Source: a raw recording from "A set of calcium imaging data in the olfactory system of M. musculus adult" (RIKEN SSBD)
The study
The authors image GCaMP signals in sensory neurons, their axon terminals in glomeruli, and mitral/tufted cells of living mice, comparing activity during nasal airflow and during odors at several dilutions.

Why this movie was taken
It is one trial of a concentration series that also has blank, butyric acid and other 'Hex' trials, made to compare odors and dilutions. The mouse is tracheotomized, with artificial sniffing (one cycle per 0.6 s, inferred). GCaMP3 (brighter when calcium rises) is in mitral/tufted cells, probably dendrites in glomeruli (inferred). Odor: 'Hex' (hexanoic acid or hexanal, unclear) 1:100, read from the file label. Odor times are not recorded; onset near 55 s is inferred from other trials, offset is unknown. Both panels show the same 509 x 24 µm strip (0.66 µm per pixel, enlarged 3x). Top: lightly smoothed fluorescence. Bottom: dF/F against the 48-53 s mean, 4 µm blur; black no change, red +30%, yellow +80%, white +150% or more, blue -25%, cyan -50%. 207 frames, 0.106 s apart, each the mean of 3 scans, cover 48.0-69.8 s of a 73 s recording. No motion or bleaching correction, so shifts or drift can mimic signal.

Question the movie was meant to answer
Does fluorescence along the strip change around the odor period, and if so where, when and in which direction?

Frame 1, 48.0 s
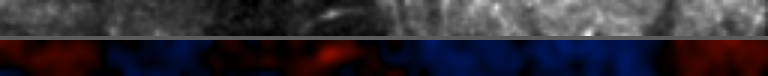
Mitral and tufted cells are the output neurons of the olfactory bulb. Each typically sends one apical dendrite into a single glomerulus, where it branches into a tuft and receives glutamate from sensory axons that share one odorant receptor. Periglomerular and short-axon cells inhibit these tufts, so an odor can raise or lower their calcium. GCaMP3 reports that calcium with a lag, smoothing individual spikes. In other work, airflow alone also drives the bulb, because many sensory neurons respond to mechanical pressure; here artificial sniffing supplies that rhythm, and the 1:100 odor will test what is added to it.

Odor is probably still about 7 s away. The finely textured, brighter patches are probably dendritic tufts in several glomeruli, separated by dim gaps that may be vessels or tissue between glomeruli. A thin curved process crossing the widest dim region is probably a dendrite.

The tufts are already uneven: the patches at the two ends of the strip sit modestly above their own baseline, while the broad bright neuropil between them sits slightly below. This could mean glomeruli at different phases of the sniff cycle, but one frame cannot separate that from slow fluctuation. The process's stronger rise, near 30%, could be slight tissue movement.

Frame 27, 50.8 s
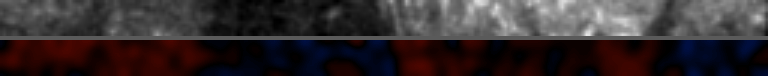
The mitral and tufted tufts pulse once per artificial sniff before any odor arrives, probably because airflow pressure drives their sensory axons. The broad neuropil and the inner end patch crest about every 0.6 s, near 48.3, 48.9, 49.5, 50.1 and 50.7 s, swinging roughly 5 to 10% around baseline. The glomerular patch beyond the dark gap beats at the same rate but about half a cycle later, so it does roughly the reverse; the outer end patch pulses more weakly. In other work airflow activates about half of glomeruli, by different amounts (PMC13116878). Different phases could reflect airflow sensitivity, input timing or local inhibition, and the movie cannot tell which.

The thin process fades by 48.6 s, returns from about 49.5 to 50.3 s and fades again. That is slower than the sniffs, and the strip hardly shifts sideways with them, so lateral movement is a poor explanation for the tuft rhythm. The process may slip slowly in and out of focus. No patch has shifted lastingly.

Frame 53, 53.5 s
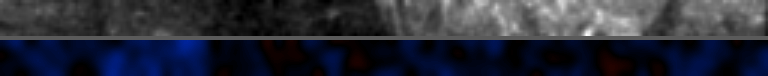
The mitral and tufted tufts keep beating with each sniff on airflow alone, the odor probably more than a second away. All patches cycle about every 0.6 s, and the patch beyond the dark gap still crests roughly half a cycle after the neuropil, so their opposition is a steady phase difference. The far patch's crests shrink from about 9% at 51.0 s to near baseline by 53.3 s while its swing stays much the same, so its average level is sagging slightly before odor.

The broad neuropil is not one unit. From 51.2 to 51.4 s only the half beside the wide dim region surges, to about 13%, its tallest pulse so far, which suggests at least two glomeruli. A small bright structure there peaks, outlasts its surroundings at 51.7 s and fades by 52.1 s. It could be a dendritic branch with slowly clearing calcium, or a brief focus shift. The inner end patch's dip at 53.5 s, about 8% below baseline, matches its earlier sniff troughs and is not a new change.

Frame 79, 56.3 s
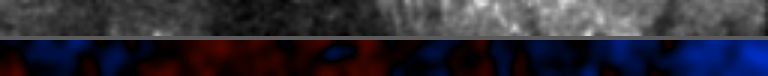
Two probable glomeruli lose their sniff beat soon after the inferred odor onset near 55 s, and none shows clear excitation. The far half of the neuropil, which had pulsed to about 13% at 54.4 s and 7% at 54.9 s, skips the pulse due near 55.5 s and sits about 7% below baseline by 55.7 s; its pulse at 56.0 s only reaches baseline. The patch beyond the dark gap crests at 55.1-55.2 s, then makes no further pulse and slides to about 12% below baseline by 56.3 s, its deepest level so far. The inner end patch still pulses near 55.5 and 56.2 s, so airflow has not stopped.

The blank trial keeps beating through these seconds, and the weaker 'Hex' trial also loses the far patch's beat, so odor is a likely cause. Inhibition is possible, but in other work suppressed mitral/tufted calcium nearly always came with reduced glutamate input (PMC8059884).

The wide dim region is slightly raised from before 55 s, so that rise is not clearly odor-evoked.

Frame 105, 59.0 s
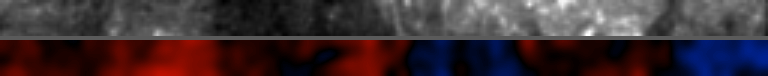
The glomerular patch beyond the dark gap stays suppressed and almost pulseless. Its tuft calcium sits about 11% below baseline through 59.0 s, some six sniff cycles after its last crest, and its swing per sniff has fallen from about 5% to under 1%. Its earlier opposition to the neuropil has therefore gone. Reduced sensory drive or odor-driven periglomerular inhibition would fit.

The end patches instead keep beating. The inner one, beside the wide dim region, crests near 57.4, 58.0 and 58.6 s and is climbing again at 59.0 s, its crests growing from about 5 to 15%; the outer one follows with crests up to about 11%. The inner patch grows similarly in the blank trial, so airflow alone probably explains it. The far half of the neuropil rises to only about 7%, while the near half pulses between roughly baseline and 10% below it.

The wide dim region brightens to about 10% by 57.3 s, then partly fades, while a small spot where the thin process probably lies stays low. Slight focus drift may contribute there.

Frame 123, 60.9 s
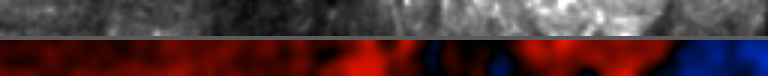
The mitral and tufted tufts outside the suppressed patch follow individual sniffs. The far half of the neuropil crests near 59.1, 59.7, 60.3 and 60.9 s and falls back toward baseline between, which matches the inferred 0.6 s cycle. Its first three crests reach about 7%; the one at 60.9 s reaches about 16%, its largest so far, but one peak does not establish odor excitation. The near half rises and falls with it around a lower level, dipping below baseline between peaks. The inner end patch peaks near 20% at 59.2 and 59.8 s, then weakens to about 10% at 60.9 s. It swells similarly in the blank trial, so odor is not needed.

The patch beyond the dark gap stays about 10% below baseline and nearly without a beat, now for more than 5 s. Lasting odor-evoked inhibition or weaker sensory input would fit. Uniform bleaching cannot explain opposite shifts, and focus drift is a weaker rival, because this patch dips at the same time in the weaker 'Hex' trial but not in the blank.

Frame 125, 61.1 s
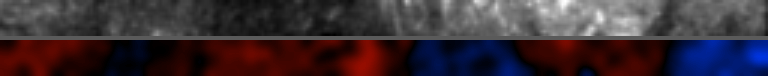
The mitral and tufted tufts of the neuropil are leaving the 60.9 s peak, probably as calcium clears between sniffs. The far half falls over two steps from about 16% to 6% above baseline. The near half, already close to baseline, slips below it in places at 61.0 s and across most of its width by 61.1 s. That shared fall fits the 0.6 s rhythm and gives no sign yet of sustained odor excitation. GCaMP3 is fast enough to contribute such falls, decaying over roughly 0.2 s in beating heart cells (PMC4630588), and similar small falls follow every sniff here, so tissue movement need not be invoked.

The end patches separate: the outer one brightens slightly at 61.0 s and stays raised, while the inner one drops to about baseline in its usual trough.

The patch beyond the dark gap stays low and nearly pulseless, still consistent with inhibition or reduced input. The wide dim region remains raised by about 10%, so a small focus change is possible there.

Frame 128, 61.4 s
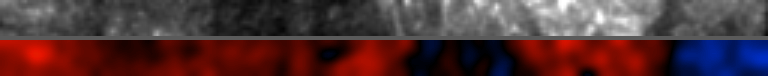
The next sniff reaches the mitral and tufted tufts now, but not all at once. The far half of the neuropil recovers first, rising at 61.2 s to about 13%, peaking near 17% at 61.3 s and holding most of that gain at 61.4 s. The peak comes only about 0.4 s after the one at 60.9 s, early for a strict 0.6 s cycle. The near half and inner end patch stay at or below baseline until 61.3 s, then climb together to around or modestly above it, while the outer end patch climbs from about 10 to 18%, more in its brightest spot. The far half also led these neighbours by a little under 0.1 s during airflow alone. Glomeruli can differ in sniff latency through their sensory input or local inhibition. The outer patch's rise needs to persist before it counts as more than a sniff pulse.

The patch beyond the dark gap does not join this rise and stays low, now for about 6 s. Lasting inhibition or reduced input still fits.

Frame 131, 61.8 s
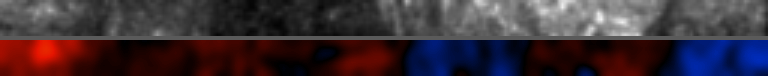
The mitral and tufted tufts of the outer end patch now hold their calcium while their neighbours lose theirs. This patch climbs to about 24% at 61.5-61.6 s, well above its earlier sniff pulses and with its strongest spot above 30%, then begins to ease by 61.8 s, whereas the inner end patch peaks at 61.5 s and returns nearly to baseline. In the two butyric acid trials of this series, strong excitation collapses from about 61.0-61.5 s, so odor delivery probably ends near then. The outer patch brightens at about that time in those trials and in the weaker 'Hex' trial, but not in the blank. A response to odor offset is therefore a better guess than late odor excitation.

In the neuropil, the far half stays raised through 61.5 s and then falls close to baseline, while the near half sinks below it again. The patch beyond the dark gap stays low throughout.

Most of the wide dim region fades alongside the inner end patch, so scattered out-of-focus signal may contribute there.

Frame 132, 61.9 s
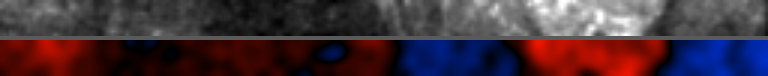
The mitral and tufted tufts in the far half of the neuropil are probably receiving the next sniff's drive. Their calcium signal jumps in one 0.1 s step from about 4% to about 21% across nearly the whole patch. This already exceeds the crests at 60.9 and 61.3 s, and whether it keeps growing will show if something is added to the sniff rhythm. With odor probably ending near 61 s, that addition could follow odor removal.

The rise stops sharply where the brighter neuropil meets the near half, which is about 8% below baseline. That edge is good evidence for two glomeruli with separate input or inhibition, and butyric acid in this series drives the near half far more strongly than the far half across the same line. The bright texture also stays largely in place, which argues against sideways movement, though a local focus change remains possible.

The outer end patch stays raised but is falling. The patch beyond the dark gap stays low and does not share this sniff.

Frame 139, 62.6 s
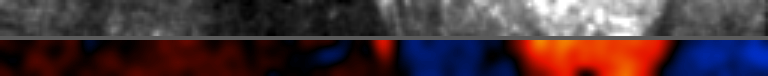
The mitral and tufted tufts in the far half of the neuropil now show the strongest excitation so far. Their calcium signal climbs to about 40% by 62.1 s, falls to about 19% at 62.4 s and returns to about 37% by 62.6 s, two pulses one sniff apart. Earlier troughs came back close to baseline, but this one stays above the 60.9 s peak, as if sniff-driven input were adding to calcium not yet cleared. The weaker 'Hex' trial shows a similar rise at this time, and the blank does not. Because odor probably ended near 61 s, this looks more like a rebound or odor-offset response than a late onset; in other work mouse glomeruli that respond after odor are largely different from those excited during it (PMC13066794).

The near half sinks to about 13% below baseline with only a weak pulse, and the patch beyond the dark gap stays suppressed, so the strong excitation is confined to one probable glomerulus. The outer end patch falls toward baseline after 62.2 s.

A narrow raised band at the near half's edge, visible for several seconds already, may be a separate dendrite or a slight shift at a steep edge.

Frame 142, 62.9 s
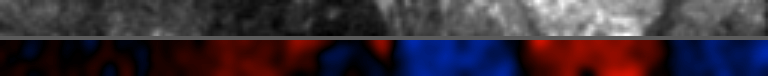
The mitral and tufted tufts in the far half of the neuropil are losing calcium, probably in the gap before the next sniff. Their signal slips only slightly at 62.7 s, then falls faster, from about 37% at 62.6 s to roughly 16% at 62.9 s. The whole patch dims together and a small unresponsive spot inside it stays in place, so sideways movement is an unlikely cause. Halving in about 0.3 s is compatible with GCaMP3, and tufts in the butyric acid trials of this series fall about as fast when their excitation ends.

The signal is now slightly below the 62.4 s trough, so the build-up from one sniff to the next has not continued. The patch is still above baseline, and the next sniff will test whether the excitation lasts.

The near half eases at 62.7 s, then deepens again to about 11% below baseline, so it still carries a weak beat on a lowered level. The patch beyond the dark gap stays low. The outer end patch reaches near-baseline levels, so its excitation was brief.

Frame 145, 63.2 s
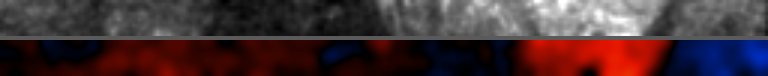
The mitral and tufted tufts probably receive the next sniff's drive at 63.2 s, about 0.6 s after the 62.6 s peak. The far half of the neuropil holds near 17% through 63.1 s and then rises to about 24%. Its signal never reached baseline between these sniffs, so its excitation persists on top of the rhythm, though well below the earlier 40%.

The near half recovers in steps, from roughly 10% below baseline to about baseline. Its low level therefore differs from the lasting suppression beyond the dark gap: this glomerulus still follows sniffs, perhaps from an inhibited or weakly driven level. The patch beyond the gap stays low throughout, which suits sustained inhibition or reduced input.

The inner end patch rises at 63.2 s too, to about 9%. Such a shared step could partly reflect a focus change, but the bright texture holds its place, the rise falls on the sniff cycle and the far patch does not join.

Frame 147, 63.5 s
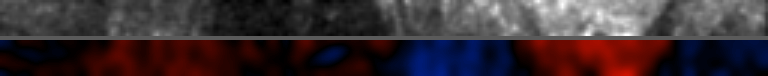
The mitral and tufted tufts in the far half of the neuropil are already losing the latest sniff's calcium. Their signal holds near 24% through 63.3 s, then slips to about 15% by 63.5 s, slightly below its level before this sniff. The peak stayed well below the 40% of 62.1 s, so the excitation persists but is weakening, as a rebound after odor removal would, though adaptation or growing inhibition would look the same.

The near half turns down sooner: it is below baseline across much of its width at 63.3 s, while the far half still holds, and more evenly so at 63.5 s. Its recovery was therefore brief, which suits weaker drive or faster local inhibition; a uniform focus change would more likely dim both together.

The patch beyond the dark gap instead eases from about 10% to about 3% below baseline as the far half fades. That hints at its sniff beat, and so the earlier opposition, returning on top of its suppression, but one rise cannot establish this. The inner end patch peaks modestly at 63.3 s, then weakens.

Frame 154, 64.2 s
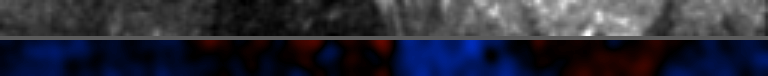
The mitral and tufted tufts in the far half of the neuropil are losing their excitation, after roughly 2 s above baseline. A sniff still lifts them from about 9% at 63.6 s to 13% at 63.7-63.8 s, a pulse of the size airflow alone usually gives, and they reach near baseline by 64.1 s. The sniff rhythm thus continues while the added excitation drains away. Fading of a rebound, adaptation or local inhibition cannot be separated here.

The near half and inner end patch pulse slightly later, near 63.9 s, to about baseline and 10%; both then fall, the near half to about 10% below baseline and the inner patch slightly below its own.

The patch beyond the dark gap is lowest at 63.9 s, about 9% below baseline, and eases to about 2% below at 64.1 s, as it did 0.6 s earlier. Its sniff beat is returning after about 8 s almost without one, again roughly opposed to the far half. That suggests recovering sensory drive or waning inhibition.

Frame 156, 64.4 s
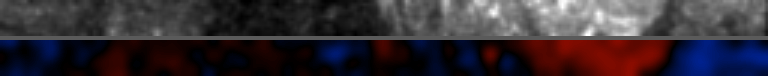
The mitral and tufted tufts in the far half of the neuropil respond to the next sniff as airflow alone makes them do. From about 2% at 64.2 s, their calcium signal rises across most of the patch at 64.3 s and reaches about 13% by 64.4 s, about 0.6 s after the pulse near 63.7 s. This is no taller than the pulse at 54.4 s, before the inferred onset, so it need not include odor excitation.

The near half and inner end patch lag again, as at 61.3 s: they remain below baseline at 64.3 s, then reach about baseline and slightly above it at 64.4 s. The repeated order, present during airflow alone too, suggests real differences in sniff latency, though a 0.1 s step is coarse.

The patch beyond the dark gap stays suppressed and deepens slightly as the far half peaks, continuing the return of their opposition and arguing against a uniform focus change.

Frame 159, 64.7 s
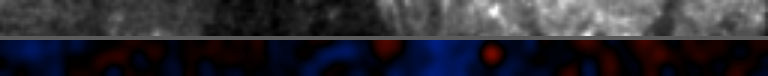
The mitral and tufted tufts in the far half of the neuropil lose their whole single-sniff rise within about 0.3 s: about 13% at 64.4 s, slightly less at 64.5 s, then a faster fall to near baseline by 64.7 s. The 64.4 s peak thus came without renewed sustained excitation. The near half sinks below baseline by 64.7 s, while the inner end patch peaks at 64.5-64.6 s, later than the far half, then fades.

The patch beyond the dark gap stays low through 64.5 s, eases at 64.6 s and reaches baseline or slightly above it by 64.7 s, its clearest release in about 9 s of suppression. Its sniff beat is regaining its earlier swing, which fits returning sensory drive or fading inhibition after the odor. Only its crest has reached baseline so far, so recovery is incomplete.

A small bright structure in the near half strengthens while its surroundings dim. It may be a single dendrite or cell body with its own calcium, though a local focus change could do the same.

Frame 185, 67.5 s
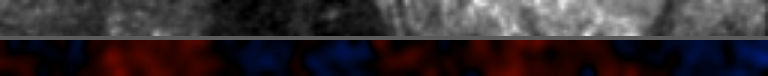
The mitral and tufted tufts are back to sniff-by-sniff pulsing like that before the inferred odor onset, so the effects suspected earlier are fading. The far half of the neuropil crests every 0.6 s, but after about 8% at 65.0 s its crests only reach 1 to 3% and its troughs dip to about 7% below baseline, so no excitation remains.

The patch beyond the dark gap is beating again. It crests near 65.3, 65.9, 66.5 and 67.1 s, each about half a cycle after the far half, and its crests climb from baseline to about 3% above, while its troughs stay about 5 to 7% below. Near-continuous suppression has therefore given way to the earlier opposition, which favors changing inhibition or input over permanent focus loss.

The inner end patch crests at about 8 to 12% near 65.2, 65.8, 66.3 and 67.0 s and dips between, so it carries airflow pulses and no sustained excitation. The low frame at 66.1 s falls in a trough shared by most patches. The near half's small bright structure fades by 66.5 s.

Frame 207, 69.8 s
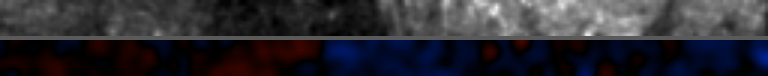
The mitral and tufted tufts end the record pulsing with airflow around baseline, with no renewed excitation. The end patches crest near 68.1 and 69.3 s at about 6 to 8%, and the patch beyond the dark gap crests about 0.2 to 0.3 s later, near 68.3 and 69.5 s, so the shared rises at 68.2 and 69.4 s are moments when one is falling as the other climbs. The far patch has recovered its full beat, with crests of 7 to 12%. The far half reaches only about 5% at 68.7 s, and the near half stays mostly below baseline, about 9% down in its deepest troughs.

A small bright structure in the near half again stays raised amid dimmer neuropil from 69.1 s, perhaps one dendrite or cell body.

Overall, the best odor candidates are the far patch's roughly 9 s loss of calcium and sniff beat, beginning just after the inferred onset, and the far half's roughly 2 s excitation near 62 s, probably after odor ended. Both appear in the weaker 'Hex' trial and not in the blank, but with untimed odor and few trials the cause is not proven.

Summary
Mitral and tufted cells collect sensory input in glomerular tufts, where local interneurons can inhibit them; GCaMP3 reports the resulting calcium with a lag. With airflow alone, from 48.0 to about 55 s, every glomerular patch pulsed once per 0.6 s, and the patch beyond the dark gap beat about half a cycle out of step with the neuropil. At the inferred odor onset the far patch stopped beating after 55.2 s and fell to about 11% below baseline until about 63 s; the far half of the neuropil skipped one pulse but no patch was clearly excited. The outer end patch then rose to about 24% at 61.6 s. The far half of the neuropil peaked near 16% at 60.9 s, reached about 40% at 62.1 s and 37% at 62.6 s, and neared baseline by 64.1 s. The far patch's beat returned from about 63.5 s, and by 69.8 s all patches were pulsing around or slightly below baseline. Lateral movement was too small to explain the rhythm; slight focus change remains possible.

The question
Yes, with limits on the cause. Fluorescence changes in different directions in different glomeruli. During the probable odor period the patch beyond the dark gap falls and loses its sniff beat (56.3-61.8 s). The far half of the neuropil (21% at 61.9 s, strongest at 62.1-62.6 s, near baseline at 64.2 s) and, more briefly, the outer end patch (61.5-61.8 s) rise late. In the two butyric acid trials strong excitation starts at 54.8-55.2 s and collapses from 61.0-61.5 s, so these rises probably follow odor offset. The weaker 'Hex' trial shows the fall and both rises, and the blank shows none of them. The inner end patch's swell near 59-60 s also occurs in the blank, so it is probably not odor-driven. Odor times remain unrecorded, only one trial of each condition was compared, and percentages are patch averages that understate the true fractional change because the detector offset was not removed.

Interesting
1. The far patch loses calcium and its airflow beat together: swing per sniff drops from about 5% to under 1% while neighbours keep pulsing. Reduced sensory drive is plausible, since suppressed mitral/tufted calcium usually comes with reduced glutamate input (PMC8059884), but inhibition is possible. Confidence is high for the change and moderate for odor as its trigger; glutamate imaging in this glomerulus and local GABA receptor block would separate the causes.

2. The far half and outer end patch respond when the odor probably ends. Odor-offset responses are known in mouse mitral/tufted dendrites (PMC13066794). Confidence is moderate; recorded valve times and odors of different lengths would test it. The sharp edge between far and near halves, also seen with butyric acid, supports separate glomeruli.

3. The far half leads the near half and inner end patch by about 0.07 s during airflow alone. In both 'Hex' trials this lead shrinks to about 0.02-0.05 s during the probable odor period, but not in the blank. Odor may shift sniff timing between glomeruli. Confidence is low, because the shift is less than one frame; faster imaging aligned to measured sniffs would test it.

